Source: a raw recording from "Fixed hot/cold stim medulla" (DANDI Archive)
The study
The authors image live larval zebrafish by two-photon microscopy while the water flowing past them is warmed and cooled, to ask how neurons of the medulla represent hot and cold.

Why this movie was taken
It is one of many planes through the hindbrain, recorded one after another, each with its own run of the temperature sequence; nobody chose it for its content, and it may be uneventful. Larva 5 days post fertilisation, nac -/-; Elavl3-H2B:GCaMP6s. The indicator is in neuronal nuclei: each small spot is a nucleus, brighter when its neuron is active. One grey panel, aimed at the medulla; neighbouring regions may be included, and the view may be rotated or mirrored. 171 frames, 0-1068 s, each a 6.3 s average of 15 raw frames, so faster changes are blurred. Pixels 0.893 µm; contrast fixed; no motion or bleaching correction; speckle is noise and focus may drift. Approximate temperatures: 24.7 °C at start; cooling 40-84 s (to 20.6); warming in steps 84-230 s (to 31.2); cooling 316-427 s (to 20.7); warming 506-557 s (to 23.9) and 634-671 s (to 29.9); cooling 766-820 s (to 26.0) and 875-932 s (to 20.4); warming 978-1016 s (to 25.9); small changes to the end.

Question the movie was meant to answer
Does the brightness of any nuclei change with water temperature, and if so, where, when and in which direction?

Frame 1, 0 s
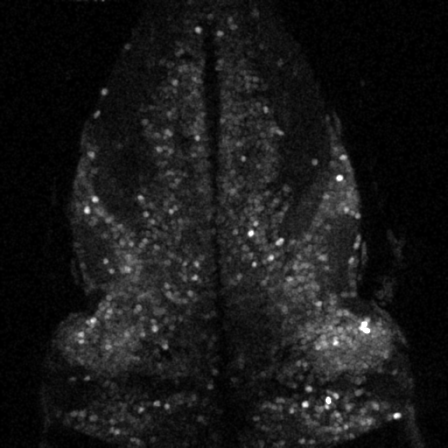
The medulla (caudal hindbrain) turns sensory input into commands for swimming, posture and autonomic control. From other work in larval zebrafish, skin temperature is detected largely by trigeminal and other somatosensory neurons, whose axons enter the hindbrain. Neurons there transform the signal, some following warming or cooling and others responding to the rate of change. Warming and cooling the water in both directions should separate those classes, although temperature also changes swimming, arousal and general neuronal excitability.

Neuronal nuclei pack both sides of a dark midline in the tapering hindbrain, which probably narrows toward the spinal cord. The nucleus-poor flanks are probably neuropil, where axons and dendrites meet and the nuclear indicator gives little signal. At the broad end, two dense lateral lobes are probably cerebellar granule-cell regions, and the band of nuclei beyond a dark gap is probably tectum.

At about 24.7 °C, before the first cooling, most nuclei are dim while a scattered minority are bright, in the medulla, the lateral lobes and the presumed tectum. These neurons may be spontaneously active, but strong expression or high resting calcium would look the same in one frame. Nuclear GCaMP6s decays with a time constant of about 3.5-4 s in other work [PMC8154985], so brightness also carries recent activity. This first image matches the neighbouring recording plane of this larva better than its own plane, so it shows the resting pattern but is not a cell-by-cell baseline.

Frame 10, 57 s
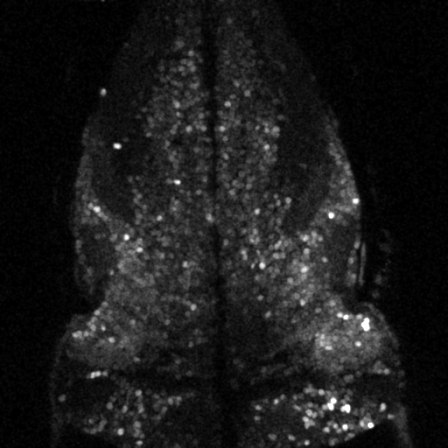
Neurons begin to be recruited in sequence during the first cooling, presumed tectum first and caudal medulla after it. Presumed tectal nuclei, mainly on one side, brighten at about 38-44 s, as the water starts to cool. Caudal medullary nuclei stay near their pre-cooling brightness through the early ramp, then between about 50 and 57 s many brighten modestly on both sides of the midline, by roughly 10-20%, with a few more near the rostral medulla. The persistently bright nuclei in the presumed cerebellar lobes change little, which argues against a uniform gain in signal.

Cold-activated input from somatosensory neurons could recruit these cells, but a swim or arousal event could produce the same widespread rise, since motor and reticular neurons share this region. One occurrence cannot separate them; persistence and recurrence at later coolings would favour temperature.

The different pattern from 0 s mostly reflects the focal plane settling over the first 25 s or so, ahead of any cooling, which leaves about 25-38 s as the usable baseline.

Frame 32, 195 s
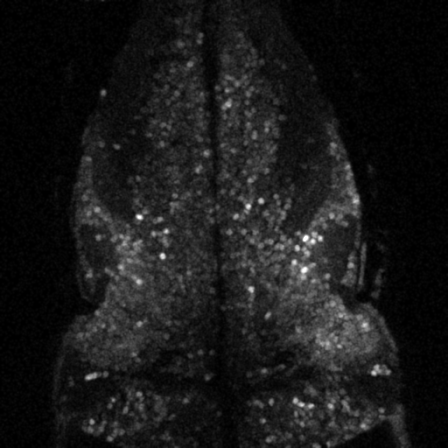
Two neuronal populations now separate around the turn from cooling to warming. The caudal medullary neurons kept gaining activity to the end of the cooling, with many nuclei on both sides brightest at about 82-88 s. Most then dimmed during the first warming step and were close to their pre-cooling level by about 107-119 s, with a further fall after 151 s. Presumed tectal neurons peak with them and fade over the same 30 s, and the cerebellar lobes dim too, so loss of cold-linked activity is not confined to the medulla. A rise held over tens of seconds cannot be one swim stretched by nuclear calcium, which clears in seconds; repeated cold-driven input or sustained arousal is needed.

Meanwhile, a smaller bilateral group in the lateral rostral medulla appears at about 107-113 s, as that warming step ends near 24 °C, and remains bright at 195 s, making them candidate warm-activated neurons. A short paramedian row appears with it but fades by 157-170 s, perhaps reflecting the warming step or movement. A small change of focal depth accompanies the 100-113 s switch and could affect individual nuclei. Opposite changes in neighbouring regions argue against a uniform gain change.

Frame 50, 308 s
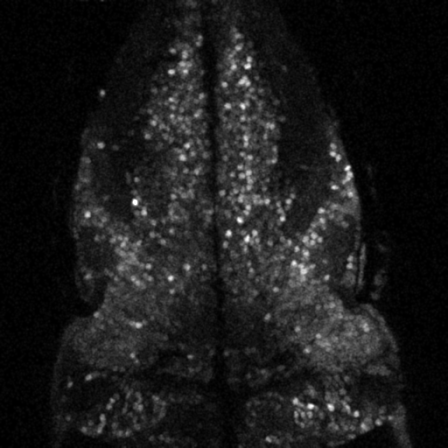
More rostral medullary neurons join the warm-active group as the water passes 28 °C, while the caudal medulla is recruited late and abruptly. The lateral nuclei already active at 195 s stay bright through 308 s. Others along the medial border of the neuropil, clearest on one side, brighten between about 207 and 245 s, around the last warming step, and stay active on the hot plateau near 31 °C. Nuclear calcium clears with a time constant near 4 s in other work [PMC8154985], so signal lasting more than a minute after warming ended means continued drive. This favours a signal of warmth itself over one of warming rate, though sustained arousal could contribute.

Caudal nuclei rise briefly at 201 and 276 s, then many on both sides brighten by 302-308 s, before the cooling due at about 316 s. A swim or arousal burst, perhaps promoted by prolonged heat, is a likely cause. Steadily dim nuclei keep the same pattern from 295 to 308 s, so this is neural activity rather than refocusing, and the cerebellar lobes do not share it.

This weakens my earlier cold-specific reading of the caudal medulla, although different neurons may be involved each time.

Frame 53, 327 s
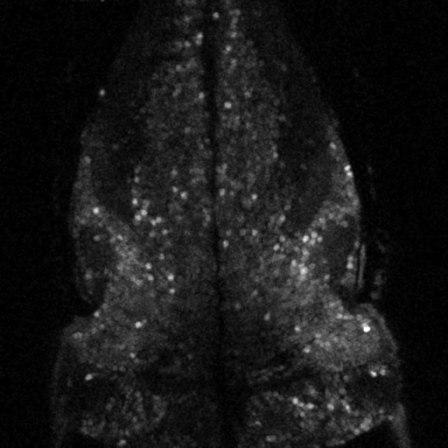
The caudal medullary burst ends within about 13 s as cooling begins, and calcium clearance after firing stops can largely account for the fall. The rise above baseline is intact at 314 s, down by about a third at 320 s and nearly gone at 327 s. Nuclear GCaMP6s decays with a time constant near 4 s in other work [PMC8154985], so even the last step needs little more than silence. Steadily dim nuclei keep their pattern through these frames, which argues against much of the loss being a change of depth. Lateral-rim neurons fade with the caudal ones, while the cerebellar lobes do not, so signal is not lost everywhere.

The water should have cooled only about 1 °C by now, and the burst began before cooling started. Its end is therefore weak evidence for inhibition by cooling; a swim or arousal bout running out is simpler. A few nuclei at the caudal tip stand out once their neighbours dim.

The lateral rostral neurons remain active on both sides, though some are dimmer than at 320 s. The 302-320 s episode still counts as caudal activity in hot water, and so against a purely cold-driven population.

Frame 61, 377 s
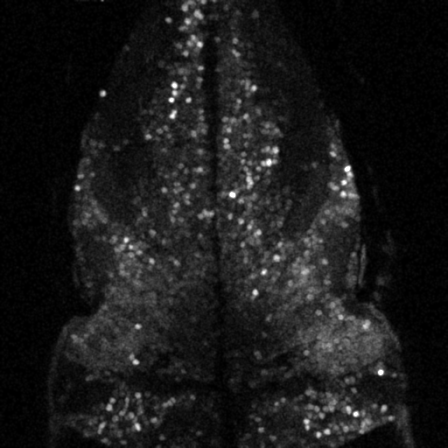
Cooling appears to be recruiting the caudal medulla a second time, while the warm-associated neurons fall away. The lateral rostral group is still bright at 333 s but much dimmer by 346-352 s, as expected if falling temperature withdraws its drive, although the tissue was still shifting in depth. A few nuclei at the lateral edge of the caudal medulla rise from about 346 s. Many more brighten between 358 and 371 s on both sides of the midline, and some strengthen further by 377 s. Several can be followed in place from 358 s, so this last rise is mostly activity rather than refocusing.

Recurrence strengthens the cold-driven interpretation. If the ramp is roughly linear, however, the water is still near 26 °C at 371 s, warmer than the starting baseline. A fixed cold threshold therefore fits poorly; sensitivity to cooling relative to recent warmth is more likely. Presumed tectal neurons brighten too, so arousal or swimming may contribute.

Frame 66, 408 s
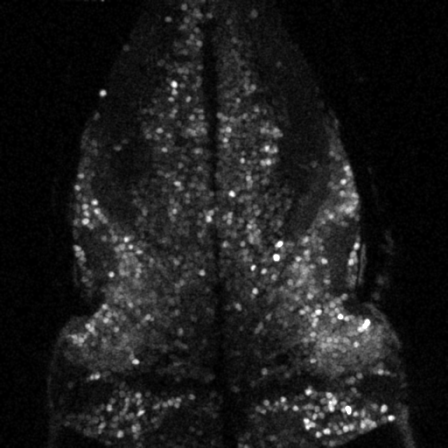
The cold-phase activity in the caudal medulla comes as repeated bursts, on top of a rostral recruitment that builds more steadily. Neurons bright on both sides of the midline at 377 s dim by 383-390 s and are still weak at 396 s. About half of the nuclei then brighten together at 402 s, some beyond their 377 s level, before the rise halves by 408 s. That drop is within reach of calcium clearance alone, given a time constant near 4 s in other work [PMC8154985]. Cooling continues throughout, so temperature alone does not set their moment-to-moment output. Cold input may instead raise the probability of swim or arousal bursts, though movements cannot be seen here.

Presumed tectal neurons, mainly on one side, brighten from frame to frame with only small reversals, and both cerebellar lobes stand out at 408 s as the caudal burst wanes. Recruitment is therefore broader than the medulla.

The focal plane has also been sliding slowly since about 345 s. Frames a few seconds apart share nearly the same depth, so the bursts are mostly activity, but comparisons with nuclei seen before the cooling are not secure. Bursting weakens my earlier picture of sustained cold drive in the caudal medulla.

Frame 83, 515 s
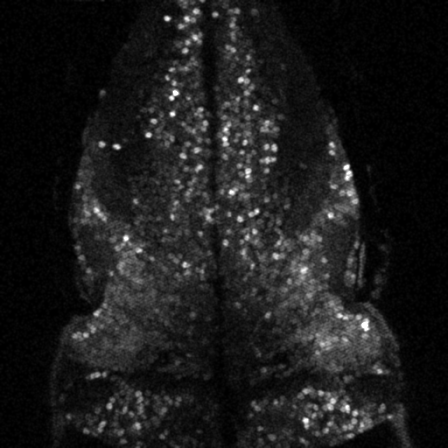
Presumed tectal and cerebellar neurons hold a sustained cold state, while the caudal medulla fluctuates on top of it. Tectal nuclei are brightest around 415-434 s, as cooling ends near 20.7 °C, with the cerebellar lobes, mainly on one side, close behind. Both then decline only slowly and remain well above their pre-cooling level at 503 s, after more than a minute of nearly steady cold. Nuclear calcium clears in seconds, so this needs continued drive. It fits a signal of cold itself with some adaptation, or prolonged arousal, better than one of falling temperature alone.

Caudal neurons brighten together at about 421, 440, 459, 503 and 515 s and sag between, most clearly at 490-496 s, without returning to their pre-cooling quiet. The 503 s rise precedes the start of warming at about 506 s, so the activity at 515 s need not be a response to warming onset; another swim or arousal burst is as likely.

The focal plane slides back between about 434 and 465 s, so slow changes in single nuclei over that span are uncertain. A bright pair in the rostral medulla holds steady from 408 to 446 s and dims during that slide, so its dimming should not be read as silencing.

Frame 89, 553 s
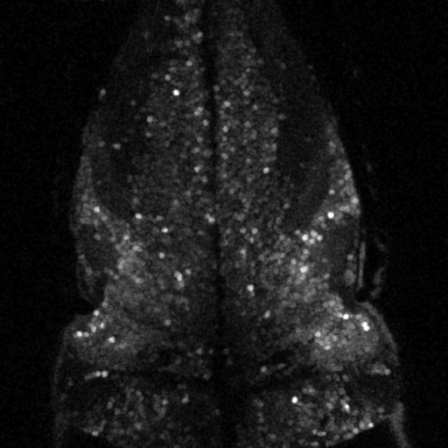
Warming from the cold plateau withdraws activity from the caudal medulla and from the regions rostral to it. About half of the caudal nuclei are active at 515 s, roughly a quarter at 521 s and a fifth at 528 s. They brighten sharply at 534 s, then are mostly weak by 547-553 s. At 534 s a bright nucleus at the lateral margin disappears while its neighbours along the edge brighten, so the brain probably shifted slightly for that frame; a swim or struggle could cause both the shift and a real burst.

Presumed tectal neurons dim steadily over the same 40 s and the cerebellar lobes dim until 534 s, consistent with losing cold or cooling input, or with falling arousal. A slow change of focal depth accompanies this warming, so the fate of single nuclei is less secure than the regional fall. A small lateral rostral medullary cluster, clearest on one side, instead strengthens by 553 s, when the water is still only about 23.7 °C. If these are warm-responsive neurons, they probably report warming relative to recent cold.

The fall through most of this warming makes the 515 s activity unconvincing as a response to warming itself.

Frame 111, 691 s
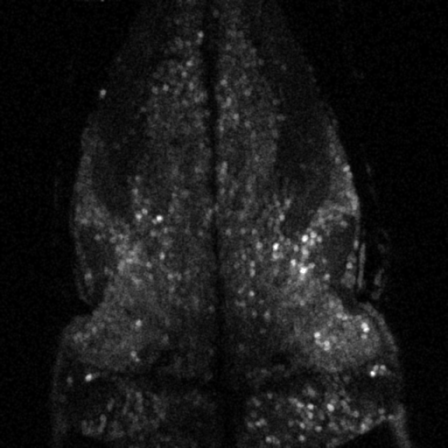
The lateral rostral medullary neurons strengthen during a second warming, which makes temperature-driven input more convincing. They stay moderately bright from 553 to 622 s, while the water holds near 23.9-25 °C. By 647 s, about 13 s into warming, several nuclei beside the lateral neuropil are brighter, including one slightly nearer the midline, and a smaller group on the opposite side also stands out, although the group as a whole gains only modestly. Several remain bright at 691 s, some 20 s after warming ends. Nuclear calcium clears with a time constant near 4 s in other work [PMC8154985], so this reflects continued drive by warmth.

Their persistence at 23.9 °C tempers my claim of warming relative to recent cold: some may simply have high resting signal.

Cerebellar-lobe neurons, mainly on one side, are bright again at 559-584 s in water near 24 °C and dim during the warming that follows. No cooling precedes this rise, so falling temperature is not their only drive; warmth may suppress them.

The caudal medulla brightens briefly around 597 and 616 s, mainly on one side, without a large temperature change, so it also has other drivers. It is mostly dim during warming. At 679-691 s the depth changes again, so the new tectal pattern is unreliable.

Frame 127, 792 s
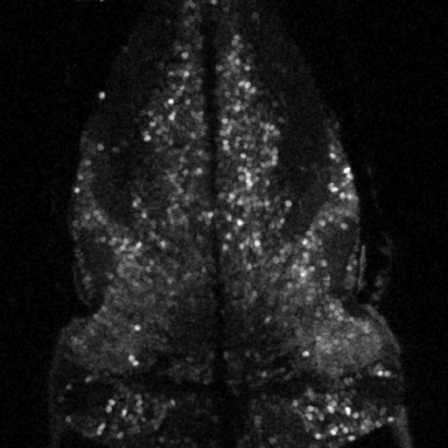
Cooling recruits the caudal medulla for a third time, now in water that is still warm, so these neurons are not simply reporting cold. They stay fairly dim on the roughly 30 °C plateau, apart from modest, mainly one-sided rises. Activity increases within about 6 s of the start of cooling at 766 s, most clearly beside the neuropil on one side, before the water can have changed by more than a fraction of a degree. By 792 s about a third to a half of the nuclei on the two sides are active, although a linear ramp would put the water near 28 °C, well above the starting baseline. Some edge nuclei can be followed from 760 s, so refocusing is not the whole explanation. So early a start could be a very sensitive response to falling temperature or a burst that happened to coincide.

In the lateral rostral medulla, part of the group weakens by 760 s, before cooling, perhaps by adaptation. The nuclei along the medial border of the neuropil instead stay bright until about 773 s and fall by 785 s, consistent with losing warm drive, although depth also changes over this step. Lateral-rim and presumed tectal neurons brighten too, so cooling-evoked arousal or swimming remains possible.

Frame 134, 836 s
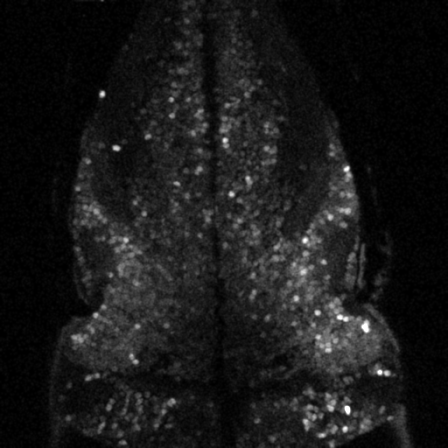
The caudal medullary neurons keep part of their cooling-evoked activity until the cooling ends, then lose it. The peak at 792 s drops within one frame, but around a third of the nuclei on both sides remain active, with a small recovery at 811-817 s, and the column bordering the neuropil and a central cluster stay recognisable to 823 s. They fade clearly by 829-836 s, once the water has settled near 26 °C. This fits drive by falling temperature with a burst on top; nuclear calcium clears too quickly to hold up the 30 s tail, though a bout of arousal that ended by chance would look similar. Many lateral-rim neurons fade too, and presumed tectal neurons slightly.

In the lateral rostral medulla, the nuclei along the medial border of the neuropil continue to decline and are close to baseline by 836 s on one side, as expected if cooling withdraws warm drive. A more lateral set stays bright mainly on one side, so the group is not uniform.

Cerebellar-lobe nuclei on that side brighten by 829-836 s, as near the end of the second cooling. However, the focal plane is also drifting back, and a nucleus becomes visible in the opposite neuropil from about 823 s, so refocusing could contribute to this rise and to the late caudal dimming.

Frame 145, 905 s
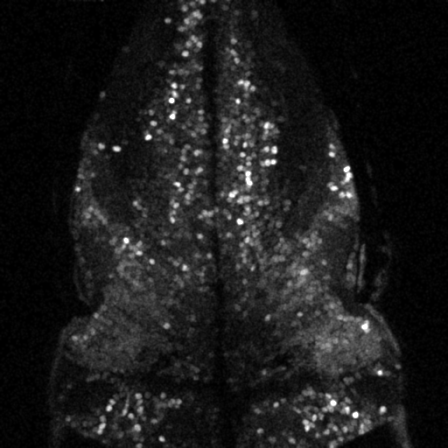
The caudal medulla is recruited by a fourth cooling, after falling quiet while the water held near 25-26 °C. Its nuclei dim on both sides through 867 s and stay weak at 892 s, already 17 s into the new ramp. About half of them then brighten strongly by 905 s, including the paired nuclei beside the neuropil, which can be matched in place from 892 s. The rise is therefore largely neural activity. Recurrence supports cooling-linked drive, but latency has ranged from under 7 to over 40 s. Cooling probably raises the chance of a collective burst, perhaps with swimming or arousal, rather than setting activity directly.

The nuclei along the medial border of the rostral neuropil, active in warm water, are back near baseline by about 873 s, before this ramp begins. A more lateral set stays moderately bright on one side to 898 s and dips in the 905 s frame; lateral-rim nuclei swap brightness in the same step, so that dip may be partly a depth shift.

Cerebellar-lobe neurons on one side were most active around 854-886 s, mostly during slow drift near 25 °C, so falling temperature is not their main drive. They are quiet in hot water, which fits release from suppression by warmth.

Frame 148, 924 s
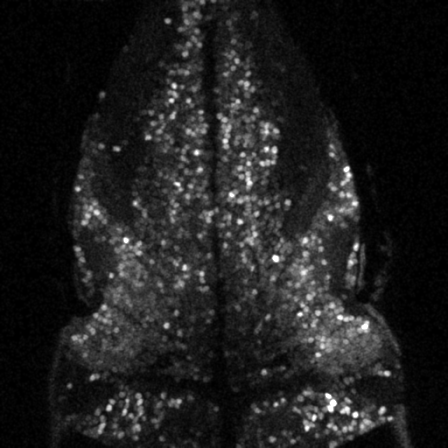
Activity in the caudal medulla persists as the fourth cooling nears its end and becomes more evenly shared among its neurons. Several of the strongest nuclei at 905 s dim by 924 s, including some in the columns on both sides, while many weaker neighbours near the midline brighten. The paired nuclei beside the neuropil remain recognisable and active, so this episode lasts longer than a single burst. Continued cooling input could sustain it while the first responders adapt, but prolonged arousal or slow calcium clearance could also contribute.

Recruitment also extends rostrally. Cerebellar-lobe neurons begin to brighten at 911 s, mainly on one side, and stand out on both sides by 924 s, along with lateral-rim neurons and one rostral medullary neuron. The tissue is blurred at 917 s and sharper at 924 s, so movement or refocusing probably exaggerates the last step. Cerebellar activity late in cooling resembles the rise near 427 s, so I may have discounted a cooling link too strongly at 905 s, although it is evidently not their only drive.

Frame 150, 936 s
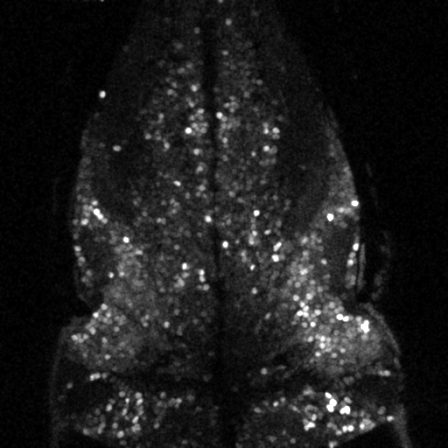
The caudal medulla loses most of its shared activity as the fourth cooling ends, while presumed tectal and cerebellar neurons keep theirs. Caudal nuclei on both sides are already much dimmer at 930 s, just before the water reaches about 20.4 °C, then change little by 936 s. The first drop leaves about half of the rise, which nuclear calcium clearance could produce in one frame if firing paused. It fits a response to falling temperature, or a cooling-triggered arousal bout, that adapts, or simply a gap between bursts.

Several lateral-rim nuclei fade almost completely in the same step, while nuclei near the midline of the mid-medulla become bright and sharp, so a small depth shift may exaggerate the drop. Steadily dim nuclei change their pattern only slightly, however.

Some paired nuclei beside the neuropil and a few near the midline remain bright, perhaps as longer-lasting responders. Presumed tectal neurons continue to brighten slightly to 936 s, and cerebellar-lobe neurons strengthen on one side while staying bright on the other. This argues against a general loss of signal and suggests that these regions follow the cold itself more closely than the caudal medulla does.

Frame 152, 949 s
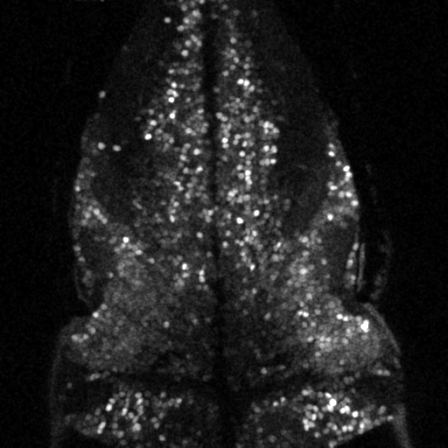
The caudal medulla is strongly active again about 17 s after cooling ended, with the water steady near 20.4 °C, so neither falling temperature nor its recent end explains the rise. Little changes to 942 s. Then, within one frame, about 70% of nuclei brighten on both sides as far as the caudal tip, and so do lateral-rim neurons, mainly on one side. The nuclei beside the midline that stood out at 930-942 s dim by roughly a third without disappearing. Part of this pattern reverses the swap at 930 s, so a small change of imaging depth may contribute, but steadily dim nuclei change their pattern only slightly.

The paired nuclei beside the neuropil remain recognisable, and several that were dim regain their signal, so most of the rise is probably a real burst, perhaps with a swim that moved the brain. Cerebellar-lobe neurons dim on both sides, which rules out a general gain in signal, though refocusing could contribute to their fall.

I therefore read too much adaptation into the loss at 930-936 s: the population had paused rather than lost its drive. Cold-sustained drive or arousal remain possible, and a signal of falling temperature alone fits less well. Nuclear calcium clears too quickly to carry activity over from the cooling.

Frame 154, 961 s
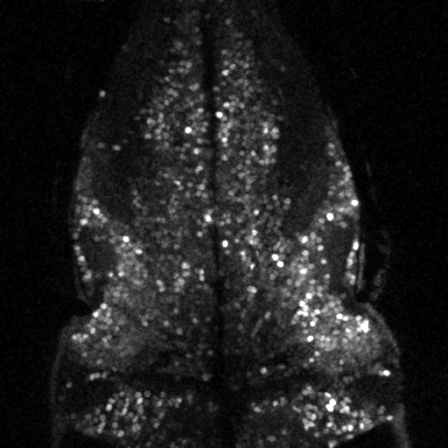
The caudal medulla stays collectively active through 955 s and then dims broadly by 961 s, while the water holds near 20.4 °C, so temperature alone does not set this episode. At 955 s many weaker neurons between the brightest ones gain signal on both sides, as if the burst had spread through the population. By 961 s the paired nuclei beside the neuropil are still recognisable but clearly dimmer, so waning activity probably contributes. However, bright nuclei appear beside the midline in the same step while many lateral-rim nuclei dim, which resembles the depth seen around 930-942 s. The plane probably drifted back after a brief displacement, perhaps from a swim or struggle, so the 949 s rise is weaker support for cold-sustained drive than I suggested.

Cerebellar-lobe neurons on one side brighten already at 955 s, before the caudal fall, and both lobes stand out at 961 s. A rostral medullary pair appears with them and persists. Refocusing could explain both, but a general loss of signal could not.

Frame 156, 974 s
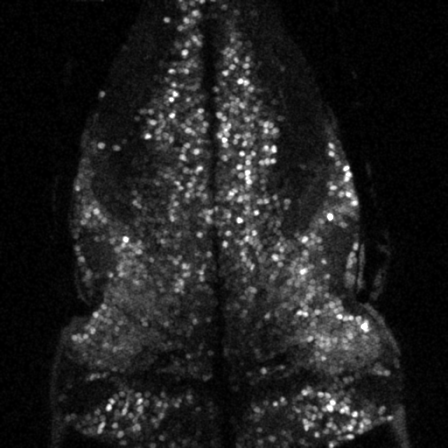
The caudal medulla becomes collectively active again while the water still holds near 20.4 °C, a few seconds before warming is due, so neither falling temperature nor warming onset explains the rise. Its neurons had not gone silent: about two-thirds of the nuclei are still moderately active at 967 s. By 974 s a column of nuclei beside the midline is bright, along with many neurons on both sides as far as the caudal tip and along one lateral rim. The paired nuclei beside the neuropil stay in place and brighten too, and steadily dim nuclei keep the same pattern, so most of this is a real burst, perhaps linked to a swim or arousal.

The midline nuclei that were brightest at 961 s dim but remain visible, so any return to the 949 s depth is small.

Cerebellar-lobe neurons and the rostral medullary pair already dim at 967 s, before the main caudal rise, and the main cerebellar lobe dims further at 974 s. The cerebellar lobes also dipped at 949 s, so activity in the two regions tends to alternate during cold. Inhibition between them is one possibility, but a shared small depth change or opposite dependence on swimming would look alike.

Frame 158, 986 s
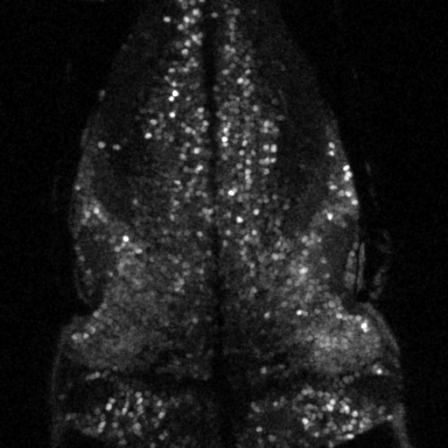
The caudal medulla loses much of its shared activity as warming begins, and this decline is fairly secure. Most of its nuclei dim on both sides by 980 s, in a frame whose steadily dim nuclei match those at 974 s closely. By 986 s the lateral-rim nuclei and the column beside the midline again resemble 974 s, yet many medullary neurons remain weaker, including the paired nuclei beside the neuropil. The lateral-rim neurons stay bright, and a few caudal neurons hold or gain signal, so this is not a uniform loss.

Warming, probably only about 1 °C so far, may be withdrawing cold drive, as suggested after 515 s. A burst ending by chance is equally plausible, with calcium clearing within seconds. Presumed tectal neurons also dim through 980 and 986 s, which favours a shared loss of drive.

The lateral rostral medullary neurons show no clear warm response yet. Many cerebellar-lobe nuclei hold at 980 s and then dim sharply by 986 s while caudal activity recovers slightly, so the two regions still move in opposite directions from frame to frame even as both decline.

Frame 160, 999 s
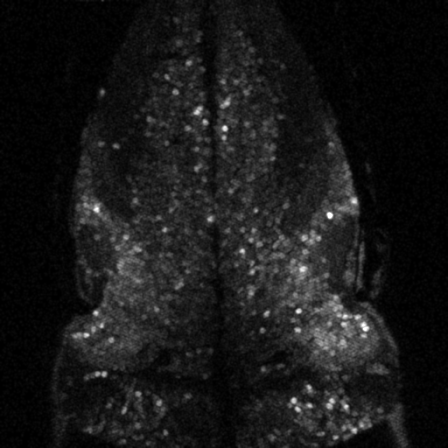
The caudal medulla becomes largely quiet as the water warms, and the first part of this loss is real neural change. By 993 s most of its nuclei dim on both sides, including the caudal tip and the paired nuclei beside the neuropil, which remain in place. A bright nucleus at the lateral edge of the rostral medulla and two beside the midline hold their signal, so this is not a uniform loss. Caudal activity has now faded during all three warmings from cold, which favours withdrawal of cold drive over a burst ending by chance, with calcium clearance slowing the fall.

The further drop at 999 s is less secure. The lateral-rim nuclei vanish and others appear beside the midline, as at earlier depth shifts, so the brighter cerebellar-lobe nuclei may be refocused rather than activated by warmth. Presumed tectal neurons also dim, so falling arousal remains possible. The lateral rostral medullary group is still visible, mainly on one side, but does not clearly strengthen, although the water is probably near 23.5 °C.

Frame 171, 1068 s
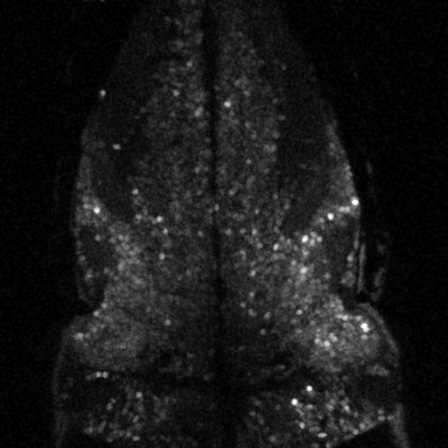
The medulla settles to a mostly quiet state near 26 °C, interrupted by one brief burst. Caudal neurons are dim at 1011-1037 s, brighten on both sides at 1043-1049 s, then fade by 1056-1068 s. The burst begins about 5 s after a small cooling of roughly 1 °C starts at 1038 s. It could be a sensitive cooling response, as at 767 s, or a coincident swim or arousal bout. Lateral-rim nuclei brighten in the same frames, so they may share this drive, although a slight depth shift could contribute. A paramedian row in the rostral medulla is bright at 1024 s, mainly on one side, and only partly persists at 1030 s. It recalls the row at 126 s and could be motor-related.

The lateral rostral group strengthens from 1011 s. Nuclei along the medial border of the neuropil on one side brighten to a maximum at 1024-1037 s, sag as the water cools slightly near 1049 s and recover partly by 1068 s, while lateral nuclei on the other side stay bright. I was therefore early in finding no warm response at 999 s, though high resting signal or refocusing could contribute.

Overall, this group is the best candidate for warmth-related activity in the medulla. Caudal neurons were recruited during all four major coolings and faded on warming from cold, but bursts at steady temperature point to shared drive from arousal or swimming.

